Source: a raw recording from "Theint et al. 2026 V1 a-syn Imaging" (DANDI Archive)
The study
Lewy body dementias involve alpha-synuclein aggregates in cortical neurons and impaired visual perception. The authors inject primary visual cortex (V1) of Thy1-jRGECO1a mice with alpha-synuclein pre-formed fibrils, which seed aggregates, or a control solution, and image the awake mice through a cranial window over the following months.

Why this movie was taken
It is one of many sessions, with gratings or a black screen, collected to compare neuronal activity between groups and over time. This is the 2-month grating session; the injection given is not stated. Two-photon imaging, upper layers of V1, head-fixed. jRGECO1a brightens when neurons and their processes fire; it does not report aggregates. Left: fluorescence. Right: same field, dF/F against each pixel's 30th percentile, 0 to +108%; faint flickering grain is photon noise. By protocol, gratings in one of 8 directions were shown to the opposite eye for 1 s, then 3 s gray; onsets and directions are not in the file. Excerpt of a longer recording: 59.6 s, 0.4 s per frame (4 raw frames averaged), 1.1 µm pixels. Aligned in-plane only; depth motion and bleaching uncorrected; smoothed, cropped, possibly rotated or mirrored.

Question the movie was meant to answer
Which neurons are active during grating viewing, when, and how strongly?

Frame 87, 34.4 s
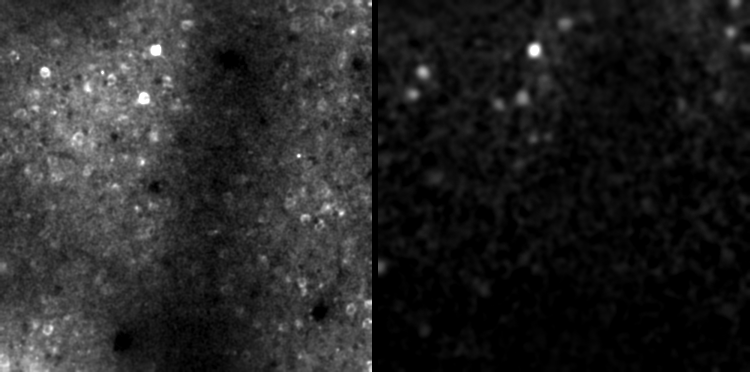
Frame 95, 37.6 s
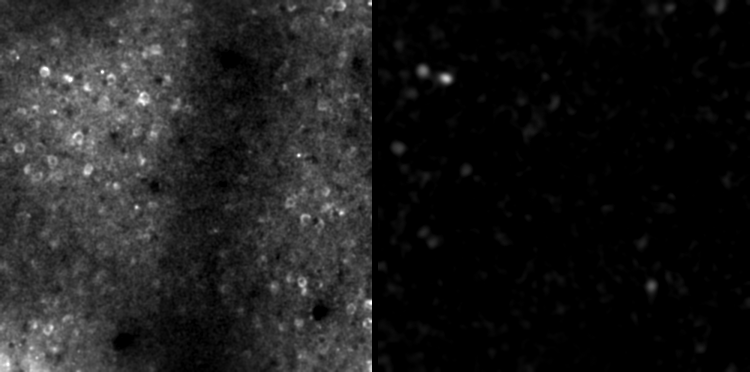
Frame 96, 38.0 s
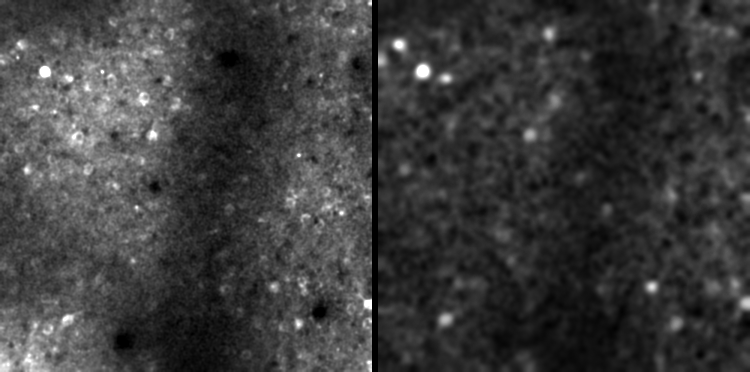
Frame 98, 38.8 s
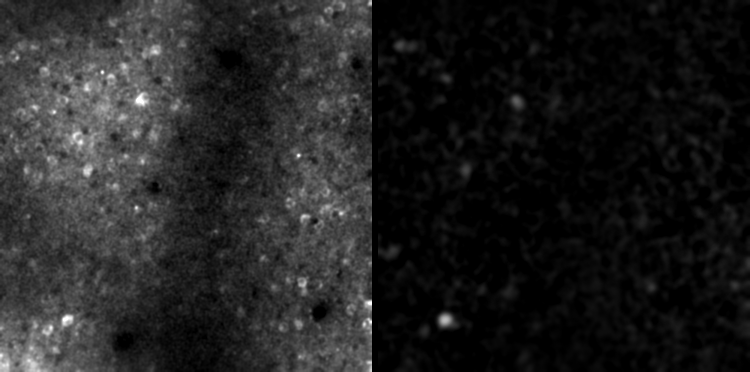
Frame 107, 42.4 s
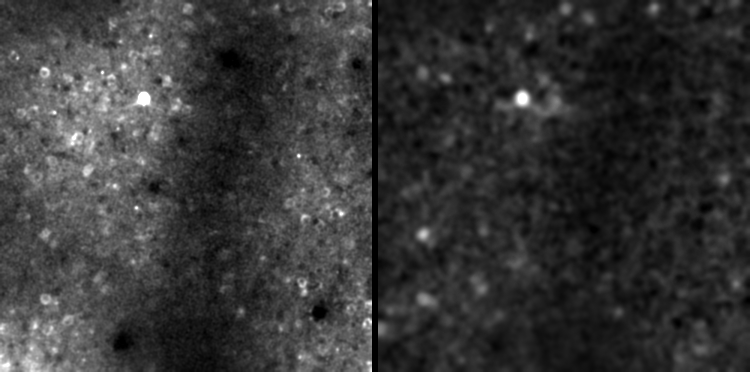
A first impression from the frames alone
Many shared volleys are double: two neuropil rises about 0.8-1.6 s apart with a dip between them. From 28 s on, the neuropil repeatedly rises, dips and rises again within one volley: 28.4 then 30.0 s, 33.2 then 34.0 s, 37.2 then 38.0 s (near silent at 37.6 s), 41.2 then 42.4 s, and 53.6 then 54.4 s (silent at 54.0 s). The volley at 44.8-45.6 s climbs in two steps. The leading somata also change between the two halves. A 1 s grating makes separate onset and offset responses an obvious candidate. Slow modulation by the drifting grating, or a twitch at stimulus onset that moves the plane, are the main alternatives. The indicator's short half-decay allows the dip. The notes treat each dip separately and do not propose a common two-phase structure. The 0.4 s sampling makes the spacing coarse, and some second rises (38.0, 54.4 s) coincide with outline changes.

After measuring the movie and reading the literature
Double bursts in visual cortex match chance
In a mouse shown gratings, visual cortex brightened about every four seconds, matching the stimulus schedule, but the apparent splitting of these bursts into two halves was no more common than a similarly jagged signal would give by chance.

The tests that would decide the claim cannot be run: grating onsets and offsets, raw frames and a z-stack are not in the files. The tests that could be run go against a common double response in this clip.

The first reader saw shared brightening of the neuropil come in two rises about a second apart, and suspected responses to the start and end of a 1 s grating. Four of the six listed pairs are clear. At 37.2, 37.6 and 38.0 s the neuropil is at +12%, -3% and +20%, with similar dips at 33.6, 42.0 and 45.2 s. The 28.4/30.0 s pair is a shoulder on a decay, and the first rise at 53.6 s is very small.

What is well supported is a single response locked to a 4 s cycle. Phase 1.6-2.4 s is raised in 14 of 15 cycles (phase chosen on the same data). All five grating movies show a 4 s fold and the one black-screen movie does not. Somata repeat their phase here but not in black screen. That this rhythm is the grating is inferred from the protocol.

Doubles are not in excess. In the reader's own window there are 8 against 8.8 in surrogates, and 6 against 5.5 for deeper dips. The average has one hump. The halves share about as many active cells as frames at that lag usually do.

Several results limit this reading. The same mouse at 1 month has a two-hump fold (p=0.001, 12 of 15 cycles), one of five grating movies. Hold-out passes by chance nearly half the time, and black screen passes weakly, so I do not lean on it. Injected doubles of 10% are found 86-96% of the time, but 5% doubles are barely above chance. Depth motion is not excluded for the 37-38 and 41-42 s events, and removing low-similarity frames flattens the fold, partly by construction. A laser-power change is disfavoured by stable puncta, although unselected puncta scale partly (0.49). Averaging four frames may hide faster structure.

One-frame dips need no special cause: half-decay in these mice is 110-180 ms (PMC6181368). The nearest work opened, PMC5519560, already describes field-wide grating-driven V1 neuropil. Nothing new is established. The source paper could not be opened. I judge this to be ordinary evoked activity with irregular fluctuation.

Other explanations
1. Onset plus offset responses, about 0.15. The deciding test, alignment to logged onsets and offsets, cannot be run. For: second peaks fall at 1.6-2.4 s of the cycle; two humps 1.2-1.6 s apart in the 1-month movie. Against: single fold here, no excess of doubles, no unusual turnover of cells. One locked hump already predicts the phase of the second peaks.
2. Modulation by the drifting cycle, about 0.1. For: most responsive Thy1-jRGECO1a cells follow a 1 Hz grating; 1.0 Hz is the top frequency in the 1-month movie. Against: no repeated sub-peaks in the main fold. 0.4 s averaging resolves 1 Hz poorly and aliases anything above 1.25 Hz; the temporal frequency used is unknown.
3. Depth motion, about 0.1, mainly for the 37-38 and 41-42 s events. The deciding test, a z-stack, is unavailable. For: pattern similarity of low-activity pixels is at the 0-4th percentile at 37.2, 38.0, 38.4 and 41.2-42.0 s but the 51st at 37.6 s. Against: in-plane shift (maximum 0.57 px) does not follow neuropil (-0.11); similarity falls with brightness just as strongly in black screen (-0.66, against -0.58), as diffuse signal would produce. The 33.2/34.0 s pair has good similarity (75th, 56th percentile). Not excluded.
4. Laser power or light leak, under 0.03. Contrast of stable puncta does not scale with the field (slope -0.02 +/- 0.06; power change predicts 1; surrounding tissue 0.86). All puncta, without selecting stable ones, gave 0.49, so this control is not clean. The rise grows with baseline (16 units at 99, 82 at 520), which excludes uniform added light but not a power change on its own.

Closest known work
Nearest: PMC5519560 (opened for passages). Layer 2/3 neuropil in mouse V1 responds strongly, reliably and coherently to drifting gratings. Same: field-wide grating-driven neuropil. Differs: OGB/GCaMP6s, 0.5-0.6 s gratings, no doublet in the passages read. Left as new in our data: nothing established; a possible session-dependent two-hump response remains a lead.
PMC6181368 (opened for passages): Thy1-jRGECO1a V1 somata follow a 1 Hz grating, half-decay 110-180 ms. Differs: anesthetized.
PMC4846379 (opened for passages): viral jRGECO1a half-decay 390 ms; non-responsive lysosomal puncta.
PMC4537103 (opened for passages): early activation and late reactivation in awake V1 after a grating flash; mentions well-known OFF responses. Differs: brief flashes; late LFP activity not evident above 200 ms.
PMC7092962 and PMC10849505, opened for passages: V1 response imaging, no neuropil doublet in the passages read.

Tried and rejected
- Hold-out on its own is weak: with nothing added it passes 45-49% of the time, and the black-screen movie also passes (0.009, 0.017; mean 0.013). The 1-month result therefore rests on its null test (p=0.001) and size (held-out mean 0.066), not on passing hold-out.
- Period search: main movie best at 3.91 s (R2 0.25; 0.18 at 4.00 s); other grating movies 3.98-4.01 s; 4.00 s kept.
- Aligning grating movies by raw frame number: mean correlation 0.26, p=0.084, inconclusive.
- Excluding frames with larger shift or low similarity flattened the main fold. It removes bright frames by construction, but means that motion is not cleared.
- Soma preferred phase: no two clean early and late groups in the main movie.
- A check crashed after part of the main movie and was redone; a check crashed and was redone in a check.
- 390 ms viral half-decay dropped for the transgenic value.
- Could processing produce it? Averaging 4 raw frames can hide or distort sub-second structure, and the raw frames were not available. The excerpt is 60 of 150 s, so other trials are unseen. No depth projection is involved.

